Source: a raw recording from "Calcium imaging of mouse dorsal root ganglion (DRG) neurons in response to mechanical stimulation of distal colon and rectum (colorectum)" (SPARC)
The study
The authors image whole ganglia ex vivo, still connected to the colorectum, to characterise how colorectal sensory neurons respond to mechanical and chemical stimuli and where they lie in thoracolumbar and lumbosacral DRGs.

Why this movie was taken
It is one of many recordings, collected across mice, ganglia and stimuli; it was not picked for what it shows. It is the L6 DRG of a female mouse, 19.7 weeks, zymosan group (not explained in the record). VGLUT2 sensory neurons express GCaMP6f (brighter when calcium rises). The file name suggests graded colorectal distension (15 to 60 mmHg); onset times are not recorded. Only a small share of a ganglion's neurons serve the colon. Top: widefield fluorescence, reduced in size. Bottom: same field, aligned, each spot's rise over its baseline relative to its surroundings (black none, white 6%), lightly smoothed; it hides field-wide changes, and focus shifts, movement or debris can light it up. Rings or crescents there during tissue shifts are probably dust. 175 frames, about 35 s (timed from this mouse's other recordings), one frame in 12 kept, so brief events can be missed. Scale unknown.

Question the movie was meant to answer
Do any neurons in this ganglion change their calcium signal during the recording, and if so which, when and how?

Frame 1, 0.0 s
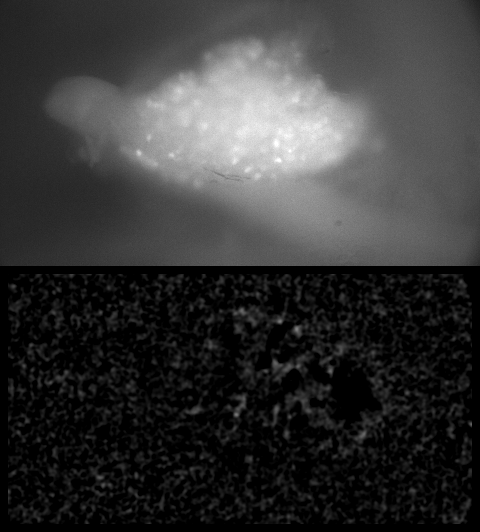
The L6 ganglion houses the cell bodies of sensory neurons, packed at its rim and surface, with pale bundles of axons leaving at both ends. Each neuron is pseudounipolar: one axon branch runs to a peripheral target, the other to the spinal cord. At this level, a minority reach the colorectum, largely through the pelvic nerve. From other work, stretch of the gut wall opens mechanosensitive channels in their endings; spikes then travel to the ganglion and can invade the soma, where voltage-gated channels admit calcium and GCaMP6f brightens within a fraction of a second, then fades more slowly. The probable test is graded distension, asking which somata fire and at what pressure. Zymosan, a yeast-wall irritant, is often used to sensitise colonic afferents, but its use here is unexplained.

For now the ganglion appears quiet. Many somata are distinctly bright, yet they do not stand out in the rise-over-baseline map, so their brightness probably reflects high GCaMP6f expression, resting calcium or shallow position rather than firing. Only faint, irregular patches rise, without clear soma outlines. A broad area near one end sits below its surroundings, which could be lower calcium or, more likely at this breadth, a slight difference in focus or tissue position.

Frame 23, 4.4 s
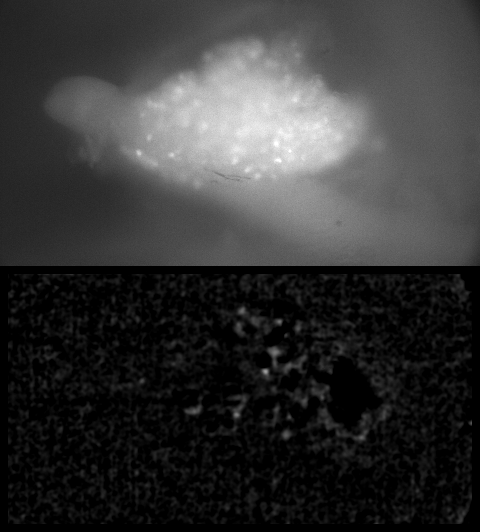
One neuron at the far end of the ganglion probably fires briefly before any stimulus arrives. A compact, soma-sized spot there brightens by almost 4% against its surroundings at about 0.8 to 1.2 s and is back to its starting level by 2 s, while the tissue around it stays still and no other cell changes with it. The rise map hides this, because the spot lies inside the area that reads as low; the raw fluorescence shows it. From other work on this preparation, a single spike gives a DRG soma a GCaMP6f rise of more than 3%, and recovery takes 1 to 2 s [PMC6513768]. One spike or a short burst would therefore fit, and its timing makes it spontaneous.

Two places in mid-ganglion rise more slowly. A compact spot appears by about 2.2 s and persists to 4.4 s, gaining only about 1%, and a less regular patch beside it strengthens from about 3 s. Low-rate firing or a slow drift in resting calcium could do this, but so could slight refocusing, so neither is more than a candidate.

The broad low area at one end persists almost unchanged. Field brightness and position are steady, so nothing yet marks the onset of distension.

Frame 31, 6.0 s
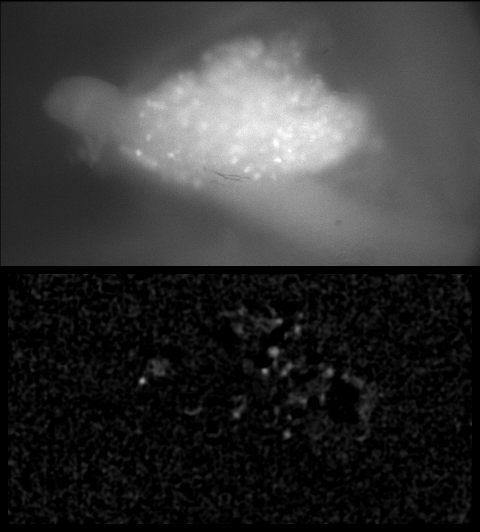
The colorectum is probably being distended for the first time at about 5.4 s, and the ganglion is tugged with it. Within a few tenths of a second the whole field brightens by nearly 1%, the image edge shifts, the low area at the far end shrinks abruptly and a broad, faint patch appears near the tapered, nerve-bearing end. In this group's published protocol, pressure is applied in four 5 s steps, from 15 to 60 mmHg [PMC6513768], and a filling gut could pull the attached nerve and ganglion. The pressure itself is not recorded here, so this is an inference.

A small neuron near the tapered end is the best candidate for a calcium rise, and it started first. Its soma-sized spot is barely above background at 4.4 s, distinct by 5.0 s and still strengthening at 6.0 s, by when the soma has gained about 3% on its surroundings. A climb over more than a second would fit repeated spikes adding calcium faster than pumps and buffers remove it. Because it began before the tug, distension did not start it, and focus change does not explain it well.

In mid-ganglion, the irregular patch has become rounder, while its compact neighbour merely persists.

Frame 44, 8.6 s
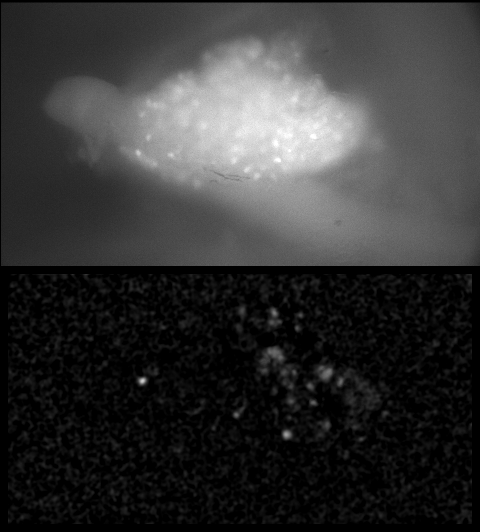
Two small neurons gain calcium signal while the ganglion holds its displaced position, probably during the first distension step. The neuron near the tapered end, already rising before the step, keeps climbing to a peak of about 6% over its starting contrast near 8.2 s and is still raised at 8.6 s. The tissue around it neither brightens nor moves with it, and the broad patch beside it fades by about 7 s, so a shared focus shift explains it poorly. Continued firing, with calcium entry outpacing removal, would fit.

The second neuron lies toward the far end, beside the diffuse patch. It barely stands out at 6.2 s, then climbs by about 7% to roughly 8.2 s, although field brightness has already levelled off by about 6.6 s. That lag would suit spikes summing in the soma of a stretch-sensitive afferent, but this neuron lies where tissue movement is strong, so refocusing could contribute.

A spot near the ganglion's long margin strengthens by only 1 to 2%, in step with the displacement, and is less convincing. The rounded mid-ganglion patch spreads into a mottled cluster, and a diffuse rise replaces the far-end low area; both favour tissue movement.

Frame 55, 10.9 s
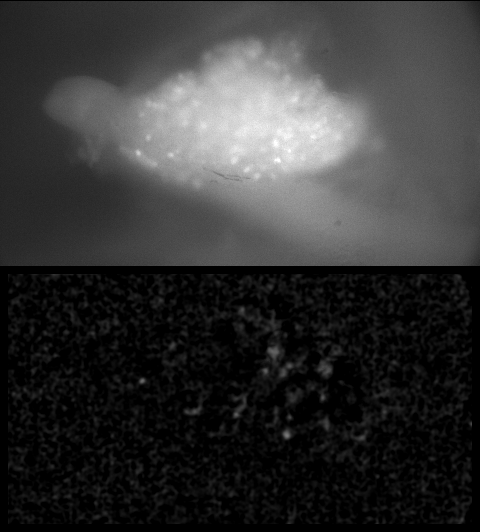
The first distension probably ends at about 10.3 s, and the ganglion relaxes back. Field brightness starts to fall then, reaching its pre-step level by 10.9 to 11 s as the image edge shifts, thin curved streaks strengthen, the mid-ganglion cluster shrinks and the diffuse far-end rise gives way to a low area. The displaced period lasted close to 5 s, the length of one pressure step in this group's protocol [PMC6513768].

The neuron near the tapered end loses part of its calcium before that release. Its excess falls from about 6% to 4% by 9.1 s, then holds until the release and weakens again to roughly half its peak by 10.9 s. Firing that slowed, letting pumps in the plasma membrane and endoplasmic reticulum catch up, would fit the first fall, but the pause shows that clearance is not complete.

The neuron beside the far-end patch dips and recovers between about 8.6 and 10.3 s and then falls with the release. An afferent would fall silent when the gut is emptied, but refocusing would dim it at the same moment, so its fall does not decide between them.

The long-margin spot stays slightly raised.

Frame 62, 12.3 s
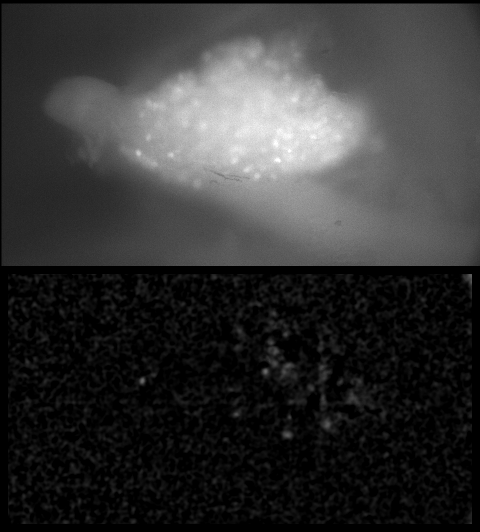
The ganglion passes through a rest between distension steps and is then probably pulled again. Field brightness keeps falling until about 11.9 s, as the low area at the far end widens, then climbs sharply from about 12.1 s as that area fills with a diffuse rise, the curved streaks fade and the image edge shifts. A second filling of the gut would do this; the gap of a little under two seconds separates it from the first.

The neuron beside the far-end patch has lost most of its signal by 11.9 s, about 1% above its opening contrast, and begins to regain it with the pull. A stretch-sensitive afferent would behave this way, but so would a cell carried out of focus and back.

The neuron at the tapered end, where the tissue hardly brightens with the steps, keeps a small, flickering excess of about 1 to 3%. Low-rate firing could sustain that.

The long-margin candidate and a compact mid-ganglion spot stay almost constant and show no transient. Another soma-sized spot strengthens from about 11.9 s beside the refilling low area, but it appears with the pull and is probably optical.

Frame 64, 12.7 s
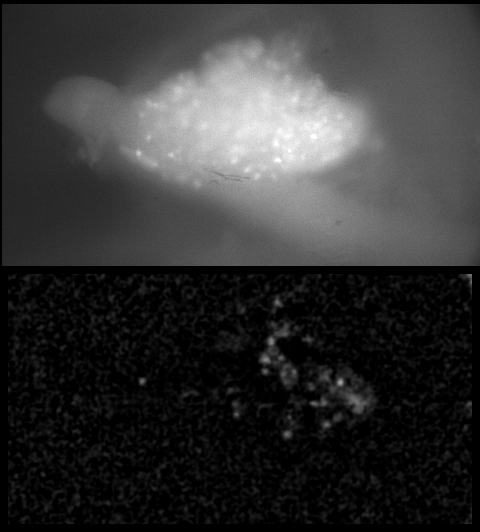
The second distension step is probably taking hold, and the ganglion is still moving into its displaced position. Within about 0.4 s the far end and a curved row of soma-sized profiles in mid-ganglion strengthen together, around a dark gap that persists, while brightness across the whole ganglion rises by about 0.7%. A volley set off by the stretch could recruit several afferents this quickly, and this is when it would be expected. However, the far-end rise is mostly a continuous patch rather than separate cells, so much of it is probably somata and out-of-focus light moving.

Two small far-end neurons merit watching. One, inside the patch, is weak at 12.3 s and stands clearly above its surroundings at 12.7 s. The other, beside the patch, gains about 3% in the same interval in the raw fluorescence, although it is not yet distinct in the rise map. Both onsets are fast enough for spike-driven calcium entry, but refocusing would look the same. A change in either while the tissue holds still would favour firing.

The spot that strengthened from 11.9 s remains weak in the map, and the long-margin candidate is essentially unchanged.

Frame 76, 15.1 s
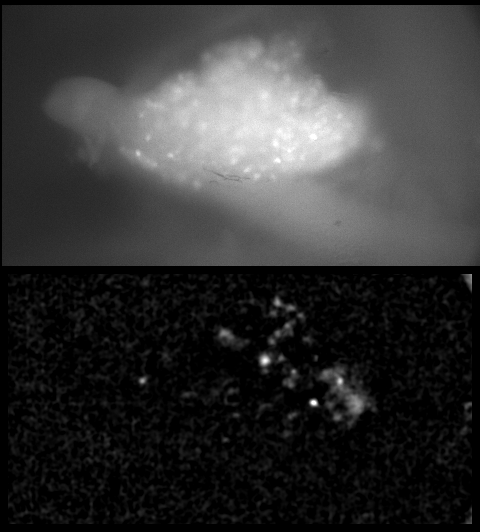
The gut is probably held at its second pressure step, and the ganglion settles by about 13.3 s and then stays nearly still, so changes after that are more informative. One small neuron beside the far-end patch is clear by 13.1 s and holds near the map's ceiling from about 13.9 to 15.1 s. Its soma hardly stood out from its surroundings at the start of the recording, so it has gained far more than a bright resting cell would. Its raw signal is now at the display limit, so its plateau cannot be judged there. A spike train in which calcium entry balances pumping would fit, but the step coincides with the pull.

A mid-ganglion soma in the curved row gains about 3% by 13.1 s, dips near 14.3 s and recovers by 15.1 s, while the tissue around it barely changes. Such a dip in still tissue looks more like varying firing than focus.

A small soma at the far-end side of the dark gap shows its first faint excess, about 2% at most. The compact soma inside the far-end patch dims only slightly.

The long-margin candidate weakens with nearby spots, and the elongated new mid-ganglion patch is probably optical.

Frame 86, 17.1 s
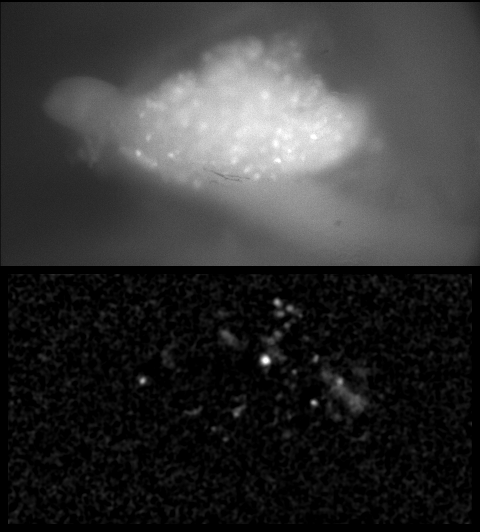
Two neurons build up calcium signal late in the second step, while the ganglion is held nearly still. The mid-ganglion soma in the curved row climbs from about 8% above its starting contrast at 15.1 s to nearly 12% by 16.7 s, in register with a bright soma, while the field around it is flat or slightly fading. A climb this slow fits sustained firing, with calcium entering faster than pumps remove it, and a step change in focus does not explain it well.

The small soma on the far-end side of the dark gap, unchanged through the first step, also becomes visible, rising from about 2% to between 4 and 5%. A neuron that ignored the weaker step and answers the stronger one would be expected of a high-threshold stretch-sensitive afferent, one of the classes known in this ganglion [PMC6513768], but the rise is still small.

From about 16.9 s the second step probably ends: the image edge shifts, the field dims and the far-end patch narrows. The neuron beside that patch drops in the map in the same frames, so its fall is not cell-specific.

The small tapered-end neuron strengthens slightly from about 16.5 s.

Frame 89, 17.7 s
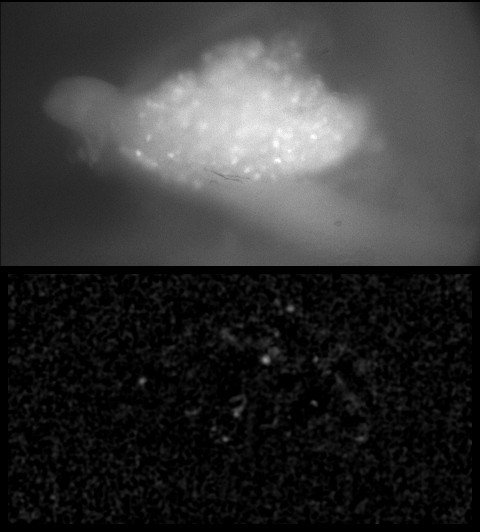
The second distension step is probably being released, and the ganglion slides back toward rest. Field brightness falls by about 1% between 17.1 and 17.7 s, the diffuse far-end patch fades in step with separate somata, and the curved streaks in mid-ganglion change shape. Afferents driven by stretch should stop firing now too, and GCaMP6f in DRG somata usually recovers over 1 to 2 s [PMC6513768], so optical and neuronal fading are superimposed and cannot be separated from timing alone.

The mid-ganglion soma loses close to half its excess but remains the clearest spot. Its earlier climb came while the tissue was still, so this shared fall does not count against it. The neuron beside the far-end patch shrinks to a faint crescent in the map, yet its raw fluorescence stays well above its opening level; it has not emptied of signal, and residual calcium or continued firing is possible.

The dark-gap soma keeps about half of its small gain. One soma at the outer end of the row outlasts its neighbours without rising, so it shows no new firing. The spot at the tapered end fades.

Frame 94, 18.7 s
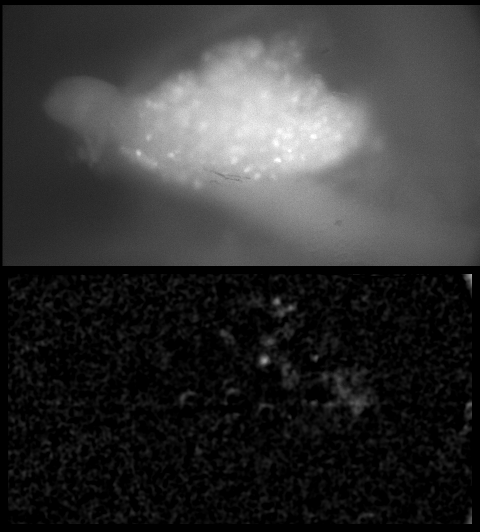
A third distension step probably begins at about 18.5 s, after a rest of about 1.5 s. Field brightness bottoms out at 18.3 s and jumps by more than 1% by 18.7 s, the diffuse far-end patch reappears, the image edge shifts and the curved streaks reverse their curvature, as expected if the tissue is pulled back the other way. The pull comes about 6.5 s after the previous one.

The mid-ganglion soma fades almost to background in the map by 18.1 to 18.3 s, though the raw fluorescence still holds about a third of its gain, and it brightens again with the pull. A decline over about one second is within the range for a DRG soma clearing calcium after spikes, so its fall and return could be an afferent following the stretch. They also coincide with movement, which could produce the same pattern.

The small tapered-end neuron fades by 18.1 s and does not return with the others. Its surroundings hardly change with the steps, so slowed firing and calcium clearance are likely there.

At the outer end of the row, a neighbouring soma emerges from 18.5 s, but in step with the shift.

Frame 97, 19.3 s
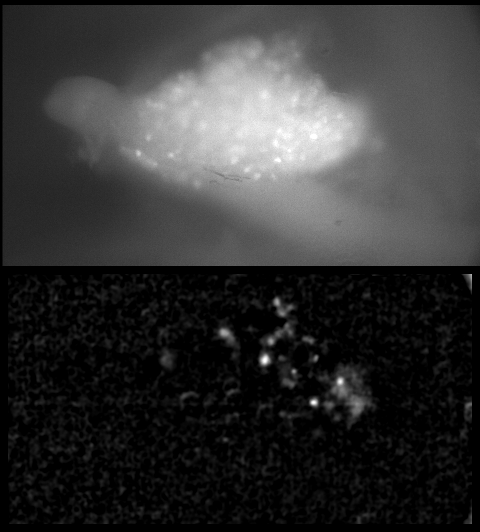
The ganglion is taking up its displaced position for the probable third distension step, and the same group of somata returns with it. The mid-ganglion soma, already bright at 18.7 s, approaches the map's ceiling. The neuron beside the far-end patch reappears by 18.9 s and is nearly as bright by 19.3 s, and a compact soma within the patch sharpens over the same frames. Most of the field-wide gain is complete by 19.1 s.

A new stretch should re-excite the same afferents, and this onset is fast enough for spike-driven calcium entry. However, the diffuse patch, elongated mid-ganglion patches and the row around the dark gap brighten too, so much of the step is probably shared movement. The two compact far-end somata gain more contrast than their surroundings, so firing may be superimposed, but small bright cells would also gain most from refocusing.

The dark-gap soma has recovered only to about 3 to 4%, and the tapered-end neuron stays dark, so not every cell follows the pull. Now that the tissue has nearly settled, a neuron that keeps rising or falls on its own would be better evidence of firing than anything in this brief interval.

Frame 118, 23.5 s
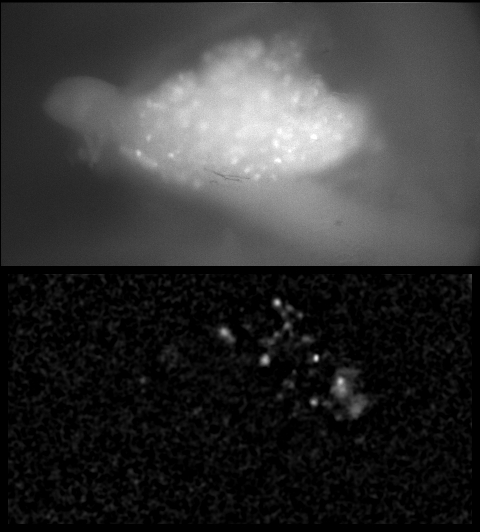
The small soma on the far-end side of the dark gap gives the best evidence so far of an afferent answering distension. Through the probable third step, while brightness across the ganglion is nearly flat from about 19.3 s, it climbs for some three seconds from about 4% to 11% above its starting contrast, peaking near 22.5 s. It hardly stood out in the raw image at rest and is now a distinct cell. The climb outlasts the tissue movement by seconds, as repeated spikes adding calcium would, and its gain exceeds that in the second step. It starts to fall just before the release at about 23.5 s, perhaps as firing adapts.

The tapered-end neuron brightens separately, by about 4 to 5% at 21.5 to 22.5 s, and fades by 23.9 s. Its surroundings and the far-end cells do not share this, so a short burst unrelated to step timing is likely.

The neuron beside the far-end patch loses much of its map signal from 20.7 to 22.1 s, but its raw signal is at the display limit and cannot confirm this. The mid-ganglion soma dips near 21.9 s and recovers by 22.9 s in nearly still tissue, so its firing may vary.

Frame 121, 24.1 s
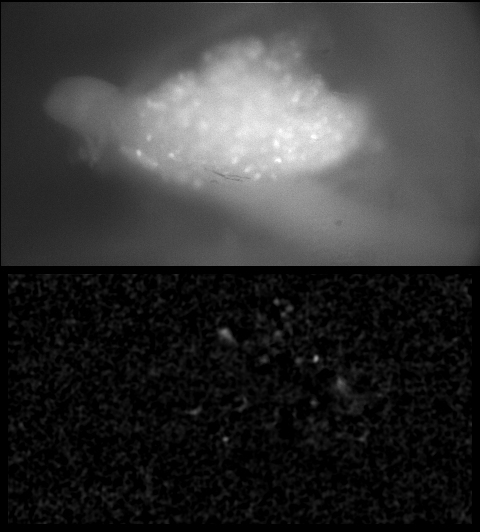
The third distension step is probably ending, and the ganglion is moving back to rest. The mid-ganglion somata, the neuron beside the far-end patch and the diffuse patch itself fade over 0.6 s as field brightness falls by about 1%, and the curved streaks absent at 23.5 s return from 23.7 s. Afferents driven by stretch should fall silent and start clearing calcium at the same time, so movement and real decay overlap here; the diffuse patch shows that movement accounts for much of it.

The small soma on the far-end side of the dark gap also dims, yet stays the most distinct spot at 24.1 s, with roughly 4 to 5% of its 11% peak left. Its decline had begun before the tissue moved, so residual calcium being pumped out is a good explanation. The elongated mid-ganglion patch also outlasts its neighbours, which shows that persistence alone would not be proof.

A small spot near the long margin appears by 23.7 s, sharpens by 23.9 s and then weakens slightly. It lies over the dark surface fibres, which probably shifted against the tissue, making it a poor candidate for a new responder.

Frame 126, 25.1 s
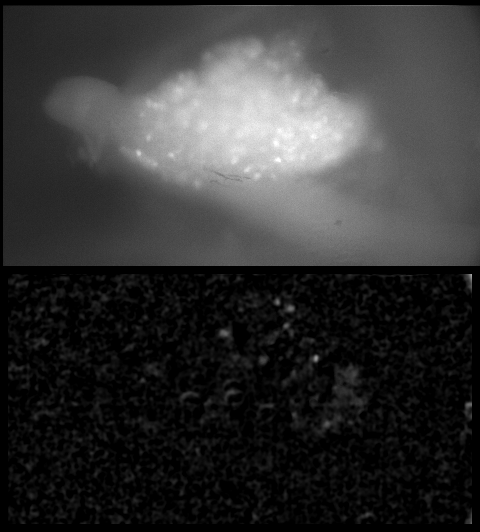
The ganglion rests between distension steps and is then probably pulled a fourth time at about 25.0 s. Field brightness falls to a low by 24.7 to 24.9 s, the diffuse far-end patch has gone by 24.5 s, and then the patch returns as the curved streaks reverse and the image edge shifts, again about 6.5 s after the previous pull.

The small soma on the far-end side of the dark gap dims to about 3% above its starting contrast by 24.7 s and starts to regain signal by 25.1 s. Calcium clearance during the rest and a new volley with the stretch would fit; because the upturn coincides with the pull, its first moments could also be positional. It does not return fully to its starting level before the next step, as expected if clearance takes longer than the rest.

Two other soma-sized spots strengthen from about 24.5 s, before the pull: one in the bulging rim, the other near the long margin toward the far end. Both are modest and could reflect low-rate firing, but the rim spot was already present and the other weakens again by 25.1 s, so refocusing is at least as likely.

The spot over the dark surface fibres vanishes by 24.5 s, supporting its dismissal.

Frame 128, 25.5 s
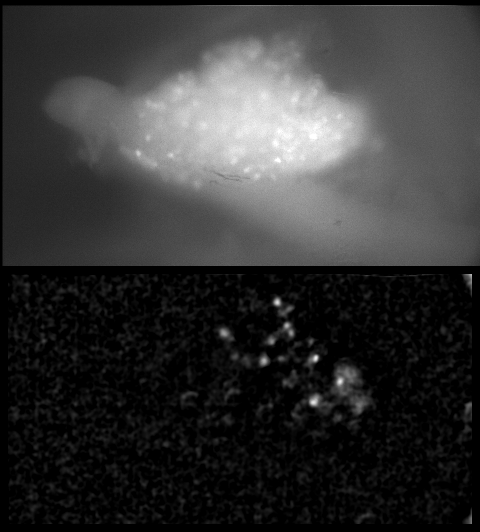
The fourth distension step is probably taking hold, and the ganglion moves quickly into its displaced position. Within 0.4 s the mid-ganglion soma, much of the row around the dark gap, the compact far-end soma and the neuron beside the far-end patch all strengthen, while the whole field brightens by more than 1%. Similar pulls began near 5.4, 12.1 and 18.5 s, each held for about 5 s. That matches a published protocol of four 5 s pressure steps, 15 to 60 mmHg [PMC6513768], better than a gut rhythm, and would place this one at the highest pressure if the order was the same.

A strong stretch could recruit many afferents this fast, but the diffuse patch rises too and the curved streaks weaken, so the joint onset does not identify responders. The neuron beside the far-end patch gains most in the map, from indistinct to near its ceiling; its raw contrast had stayed high through the rest, so much of this apparent jump is positional.

The dark-gap soma adds another 2 to 3%. In the rim, one soma brightens as its close neighbour dims, which tilting tissue would also produce, and the spot toward the far end of the long margin disappears.

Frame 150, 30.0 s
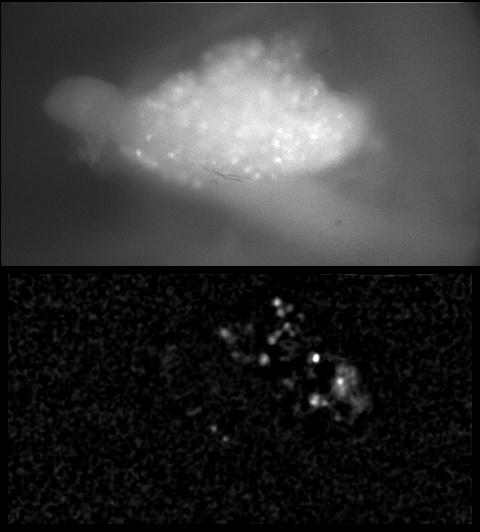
The small soma on the far-end side of the dark gap gives its largest response during the probable fourth and strongest distension step. It reaches the map's ceiling by about 26.4 s, and the raw fluorescence shows it rising by about 13% over its starting contrast by 26.8 s and holding between 11 and 14% until 30.0 s. The ganglion had settled by about 26 s, so a spike train with calcium entry balancing pumping explains the continued rise and plateau better than focus. Across the recording it has gained nothing in the first step, about 4% in the second and 11% in the third. Such graded recruitment would fit a high-threshold stretch-sensitive afferent, though tissue displacement also grows after the first step and pressure was not recorded.

The neuron beside the far-end patch and the compact soma in the patch stay bright through the step. The mid-ganglion soma fluctuates between about 6 and 9%, with dips near 28.4 s, and may be firing irregularly. The tapered-end neuron stays dark, so it does not follow distension.

The image edge shifts at about 30.0 s, as the step probably ends. Two tiny spots by the dark surface fibres are probably displacement.

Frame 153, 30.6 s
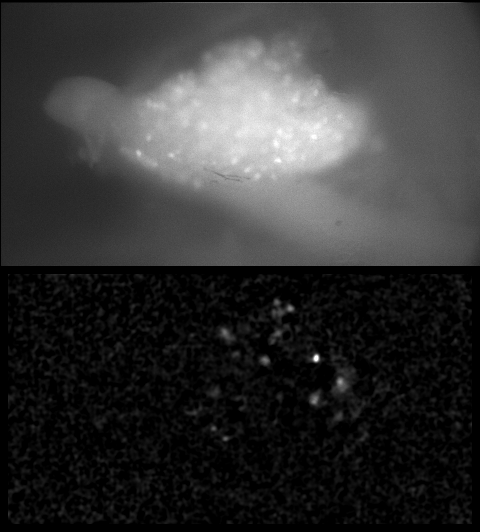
The fourth distension step is probably being released, and the ganglion moves back while the dark-gap soma still holds much of its calcium signal. Over 0.6 s the diffuse far-end patch, the compact soma within it and the mid-ganglion soma all dim as field brightness falls by about 1%. This shared fading is largely movement, with any real loss of afferent firing hidden inside it.

The small soma on the far-end side of the dark gap looks almost unchanged in the map only because it exceeds the ceiling. In the raw fluorescence it has already dropped from about 13% to 10 or 11%, and its bright core narrows. That start of a decline right after release is what an afferent would show when firing stops and pumps begin to clear the load. It still stands out more than its neighbours, which fits the larger calcium rise it reached in this step.

The neuron beside the far-end patch dims in the map, but its raw contrast against its surroundings is unchanged, so its fading so far is shared with the field. In the rim, one soma dims as its close neighbour gains slightly, which tilt would do more readily than opposite changes in firing. No new responder appears.

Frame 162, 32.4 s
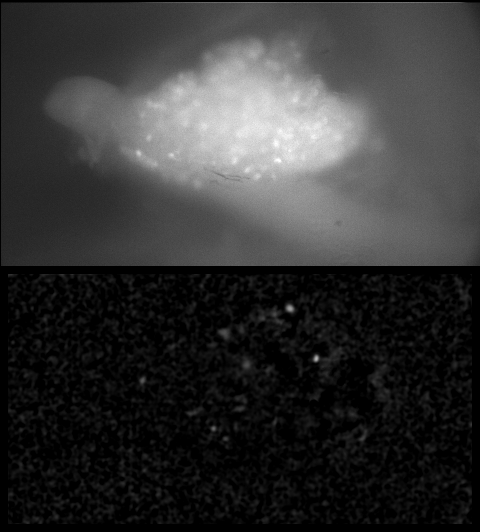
The small soma on the far-end side of the dark gap is clearing its calcium after the last distension step. Its excess falls from about 10% at 30.8 s to 6% by 31.6 to 32.4 s, and it is still the most distinct of the cells that brightened with the steps. Its decay takes about two seconds, longer than the roughly one second over which the field settles, so tissue movement is unlikely to be the whole cause. Pumps removing the load left by a spike train would fit, with recovery a little slower than the 1 to 2 s usual for DRG somata in this preparation [PMC6513768].

The mid-ganglion soma and the far-end patch are nearly gone by 31.4 to 31.8 s, and a low area replaces the patch, as before the first step. No fifth pull comes, about 7 s after the fourth began, which supports a four-step stimulus rather than a continuing rhythm.

A spot at the tapered end emerges by about 32.2 s, with a rise of some 3% against quiet surroundings. This is the same neuron that brightened twice before, and a short spontaneous burst is likely.

One rim soma strengthens slightly as its neighbours fade, which could be low-rate firing or tilt.

